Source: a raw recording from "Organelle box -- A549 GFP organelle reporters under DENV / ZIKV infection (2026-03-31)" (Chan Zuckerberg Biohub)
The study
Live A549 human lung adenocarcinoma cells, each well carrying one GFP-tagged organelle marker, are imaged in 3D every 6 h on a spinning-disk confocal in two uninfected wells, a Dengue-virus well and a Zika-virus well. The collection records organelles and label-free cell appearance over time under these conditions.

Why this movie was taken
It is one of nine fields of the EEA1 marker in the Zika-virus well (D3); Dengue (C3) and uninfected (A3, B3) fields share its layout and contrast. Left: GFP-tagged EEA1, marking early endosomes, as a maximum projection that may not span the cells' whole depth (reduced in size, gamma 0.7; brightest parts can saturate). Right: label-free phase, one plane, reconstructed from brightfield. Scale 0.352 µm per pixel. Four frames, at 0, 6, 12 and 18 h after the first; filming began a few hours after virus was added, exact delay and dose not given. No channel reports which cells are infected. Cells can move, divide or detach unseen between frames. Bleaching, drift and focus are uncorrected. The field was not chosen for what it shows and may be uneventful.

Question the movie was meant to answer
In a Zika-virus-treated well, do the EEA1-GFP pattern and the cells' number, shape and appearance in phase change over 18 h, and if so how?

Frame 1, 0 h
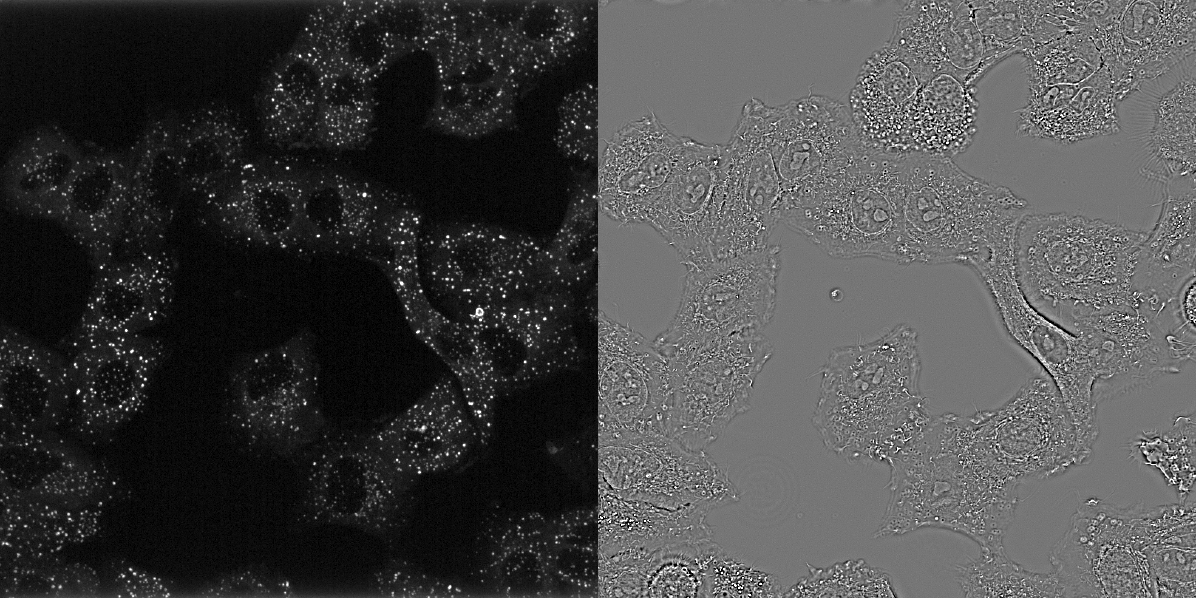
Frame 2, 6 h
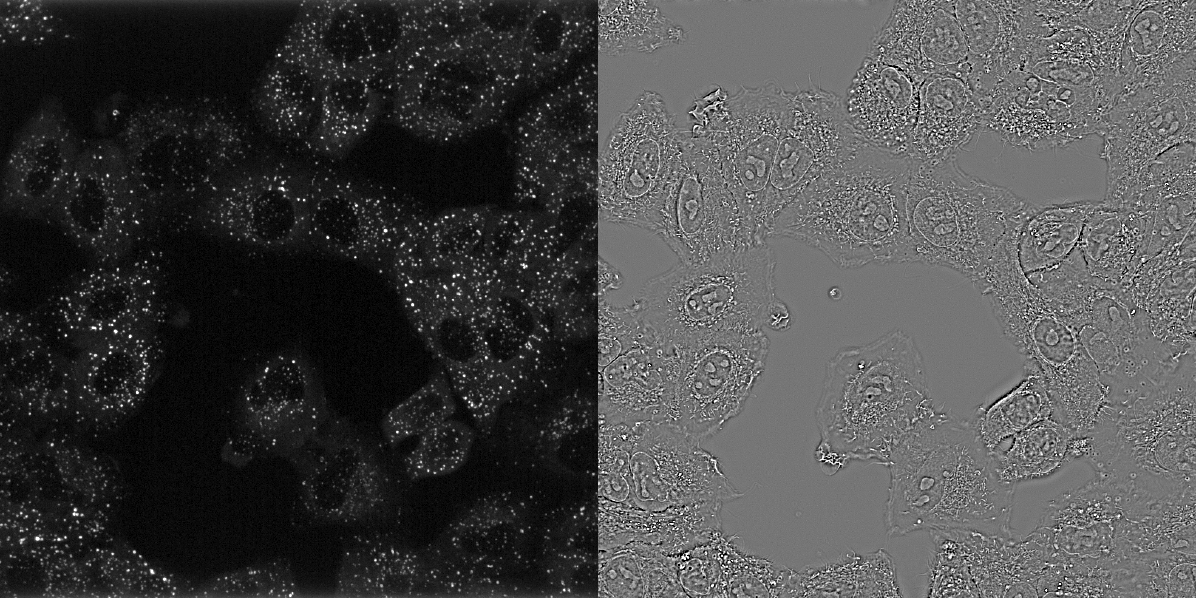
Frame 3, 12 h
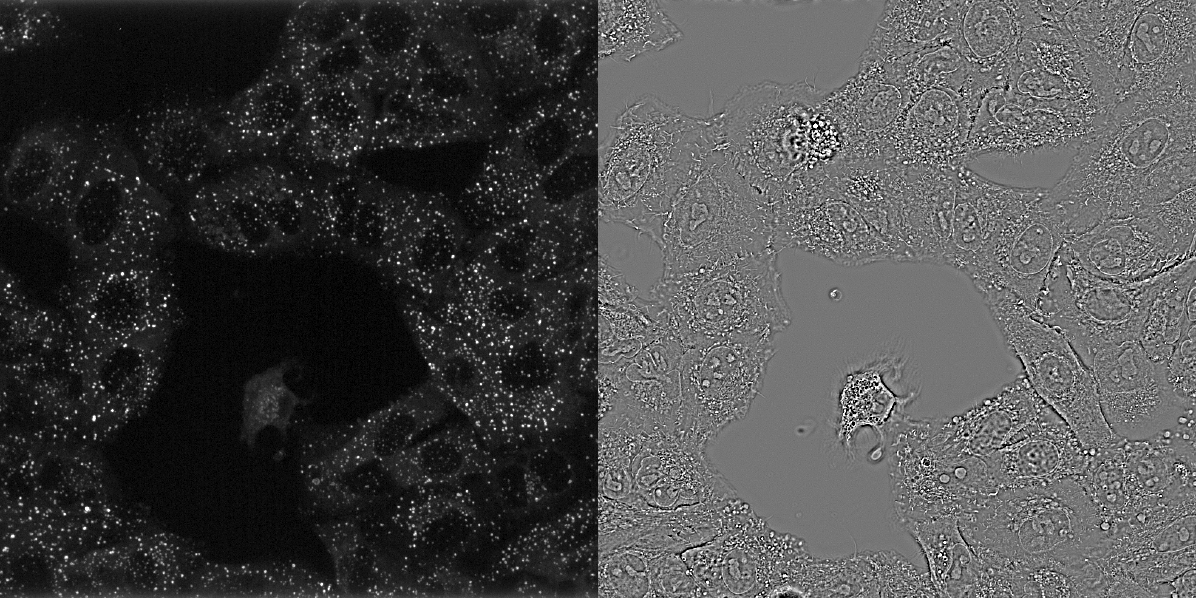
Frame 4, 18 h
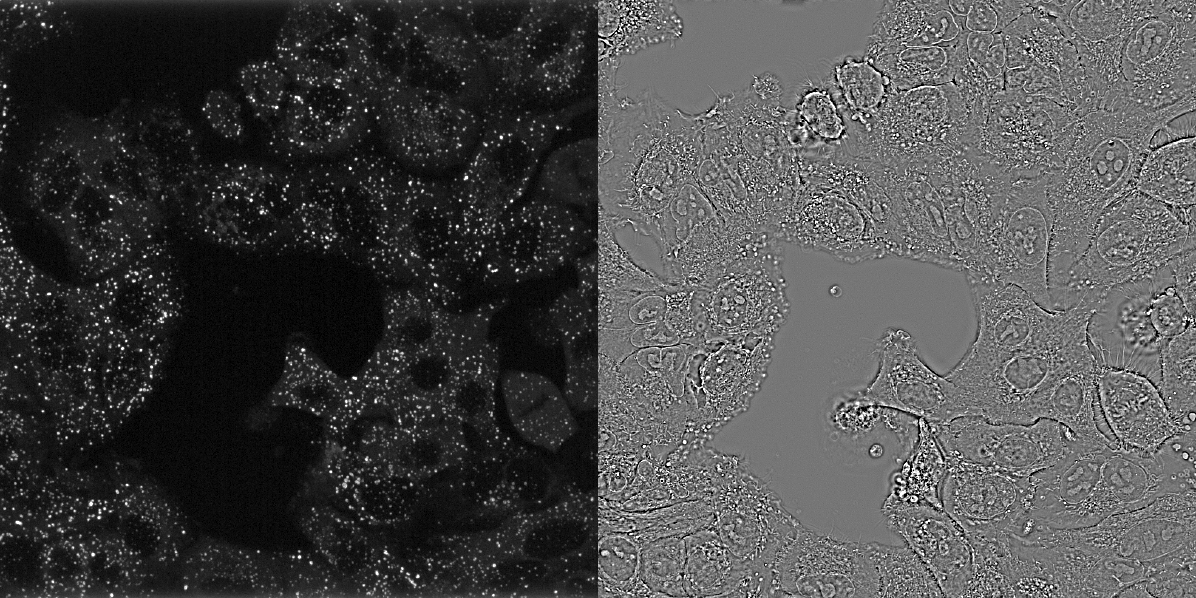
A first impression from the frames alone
EEA1 shifts from puncta to haze while the dying cell is still attached, with possible warning signs at 6 h. At 6 h this cell is still spread, but its bright EEA1 puncta crowd around the nucleus, its lamella is hazy and puncta-poor, and a small blebbed body sits at one corner. At 12 h it is contracted, with brighter haze and weaker puncta; at 18 h only a granular remnant with faint EEA1 seems to remain. EEA1 needs PI3P and Rab5 to stay on endosomes, so loss of membrane EEA1 may precede detachment. Identity across the 6 h gaps, and the idea that perinuclear crowding is an early sign, are inference. Thickening alone could raise the haze.

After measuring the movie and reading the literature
A shrinking cell loses its bright endosome spots
In one lung cell that shrank to about 40% of its area between 6 and 12 h, the bright early-endosome spots almost vanished while it was still attached, but the cause is untested, the supposed warning signs at 6 h also appear in uninfected cells, and nothing links the event to the virus.

The tests that would settle this, the raw 3D stack, death dyes and a PI3P probe, cannot be run here. What can be said concerns one cell.

Early endosomes carry EEA1, a tether held on the membrane by PI3P and Rab5 (established knowledge; PI3P dependence). The first reader saw EEA1 change from spots to haze in a dying cell, with possible warning signs 6 h earlier. The late change is real in the pixels. The warning signs are not supported.

At 0 and 6 h the cell is flat with many bright spots. At 12 h it has contracted to about 40% of its area and is granular. Mean spot contrast is 43, against 115 and 123, and spots hold 6% of the signal instead of 24 to 25%. Weak fine spots do not become rarer. The residual spots are narrow, and 6 h spots pasted onto the 12 h cell are detected (39 bright against 7), so lateral blur or masking by haze does not explain it. The cell's outline placed over all six movies matched its low spot share in 2 of 4329 overlapping windows, both dim and uninfected, and in 0 of 1579 windows with bright haze. Eight rounded, mitotic or small bright-edged cells keep more contrast, the lowest 63. Against this reading, a spread neighbour at 6 h falls to 58, so weak spots alone do not mark death.

The haze is less informative. It rises per pixel, but summed over the cell it falls (270k to 183k); shrinkage is enough to explain it. A maximum projection could also miss spots in a taller cell and does not conserve totals, so movement to the cytosol, loss and degradation cannot be separated.

The 6 h signs fail their controls. Spots are no more crowded around the nucleus at 6 h (1.19x) than at 0 h (1.56x), and uninfected cells from one movie give 0.73x to 1.23x. Hazy lamellae and edge bodies occur in uninfected cells too.

The granular object at 18 h fits the same cell's remains (inferred). One dead-looking uninfected cell has similar haze and weak spots, so this end state does not need virus, and a review places Zika-induced apoptosis in A549 near 48 h. None of five other movies follows a cell through the change.

Best explanation: late loss of endosomal EEA1 in one probably dying cell. The nearest opened paper shows EEA1 leaving endosomes when PI3P is lost in viable cells; proteases of cell death act on EEA1 and other endosomal proteins. The result is plausible and largely expected; the cause is untested. The record has no paper.

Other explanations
1. Thickening or contraction alone. For: area falls to about 40%, haze per pixel rises 2.2 to 2.6 fold while integrated haze falls. Against: 8 of 8 rounded, mitotic or small bright-edged cells keep higher contrast. Explains the haze rise (70%), not the spot loss (10%).
2. Bright spots outside the projected depth, or axial defocus. For: the projection may not span the cell, and a contracted cell is taller; narrow residual spots do not exclude it. Against: neighbours and the cell's edges are sharp, and rounded cells, also tall, keep spots. The raw stack is needed. About 20%.
3. Loss, degradation or leakage of EEA1-GFP rather than redistribution. For: total falls from 393k to 210k. Against: the maximum projection undercounts thick cells. About 35%, overlapping with the main explanation.
4. Autofluorescence of a dying cell making the haze. For: no unlabelled control. Against: one granular mass in this field shows little signal (panel 3). About 15%.
5. Ordinary variation in spot brightness between living cells. For: the neighbour at 6 h (contrast 58) and two windows on dim uninfected cells with equally low share. Against: none of them has bright haze, contraction or granularity. About 7%.
6. Mitotic rounding. For: one uninfected mitotic cell has contrast 63, share 0.083. Against: this cell is angular and granular with no mitotic figure, and a remnant follows. About 5%.
7. Different cells across the gaps. Against: positions overlap in an otherwise empty gap at 6 and 12 h. About 10% for 6 to 12 h, 25% for 12 to 18 h.
8. Perinuclear crowding and edge bodies as early signs of death. Against: no rise from 0 h, and both seen in uninfected cells. About 5%.

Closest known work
Nearest opened: PMC8946653 (matching passages), Vps34 inhibitor in Balb 3T3 cells. Same: EEA1 leaves early endosomes when PI3P is lost (signal about 12% of control at 60 min, protein not degraded). Differs: viable drug-treated cells, endogenous EEA1 by staining, no death. Left as new: only that bright EEA1-GFP spots went from one attached, contracting, probably dying cell.
PMC6453936 (opened at passages): caspase-1 cleaves EEA1 at Asp127/132 and EEA1 is released, in macrophages. Same: a death-associated protease acts on EEA1. Differs: inflammasome activation, biochemistry; no imaging of spots in a contracting epithelial cell in the passages read.
PMC5253419 (opened at passages): in apoptosis SNX1 and SNX2 are cleaved and Vps26 delocalises from endosomes; its introduction says Rabaptin-5 (a Rab5 effector) cleavage stops endosome fusion. Same: endosomal machinery dismantled in apoptosis. Differs: EEA1 used only as a marker in the passages read; not live.
PMC8835863 (review, opened at passages): Zika-induced apoptosis in A549 around 48 h, later than this movie probably covers. Differs: no endosome imaging in the passages read.
PMC7766445 and PMC4581211 (abstracts only): caspase cleavage of Beclin-1 in dengue or RNase L settings.

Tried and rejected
- Crowding around the nucleus at 6 h as a sign: rejected, no rise from 0 h, and within the uninfected range. Outlines drawn by hand; no formal test; the uninfected cells come from one movie.
- Haze as a direct measure of released EEA1: rejected, integrated haze falls.
- Lateral blur (matched blurring) and masking by haze (spot injection): neither explains the loss. Axial coverage cannot be tested here.
- Low spot share alone as a mark of dying cells: rejected, two windows on dim uninfected cells are as low and the neighbour at 6 h is weak.
- A survey of other dying cells for a rate: not possible; granular masses in dense areas overlap living cells. The contracted cell at 18 h near (322,475) has contrast 130 and share 0.235, which would speak against spot loss in every contracting cell, but the mask overlaps neighbours with bright spots, so it is undecided.
- The small bright-edged cells at 18 h keep spots (panel 4); they may be daughters or dying cells, so they do not decide the matter.
- Saturation is below 0.12% of pixels in every frame. Bleaching is unlikely since neighbours keep their spots.

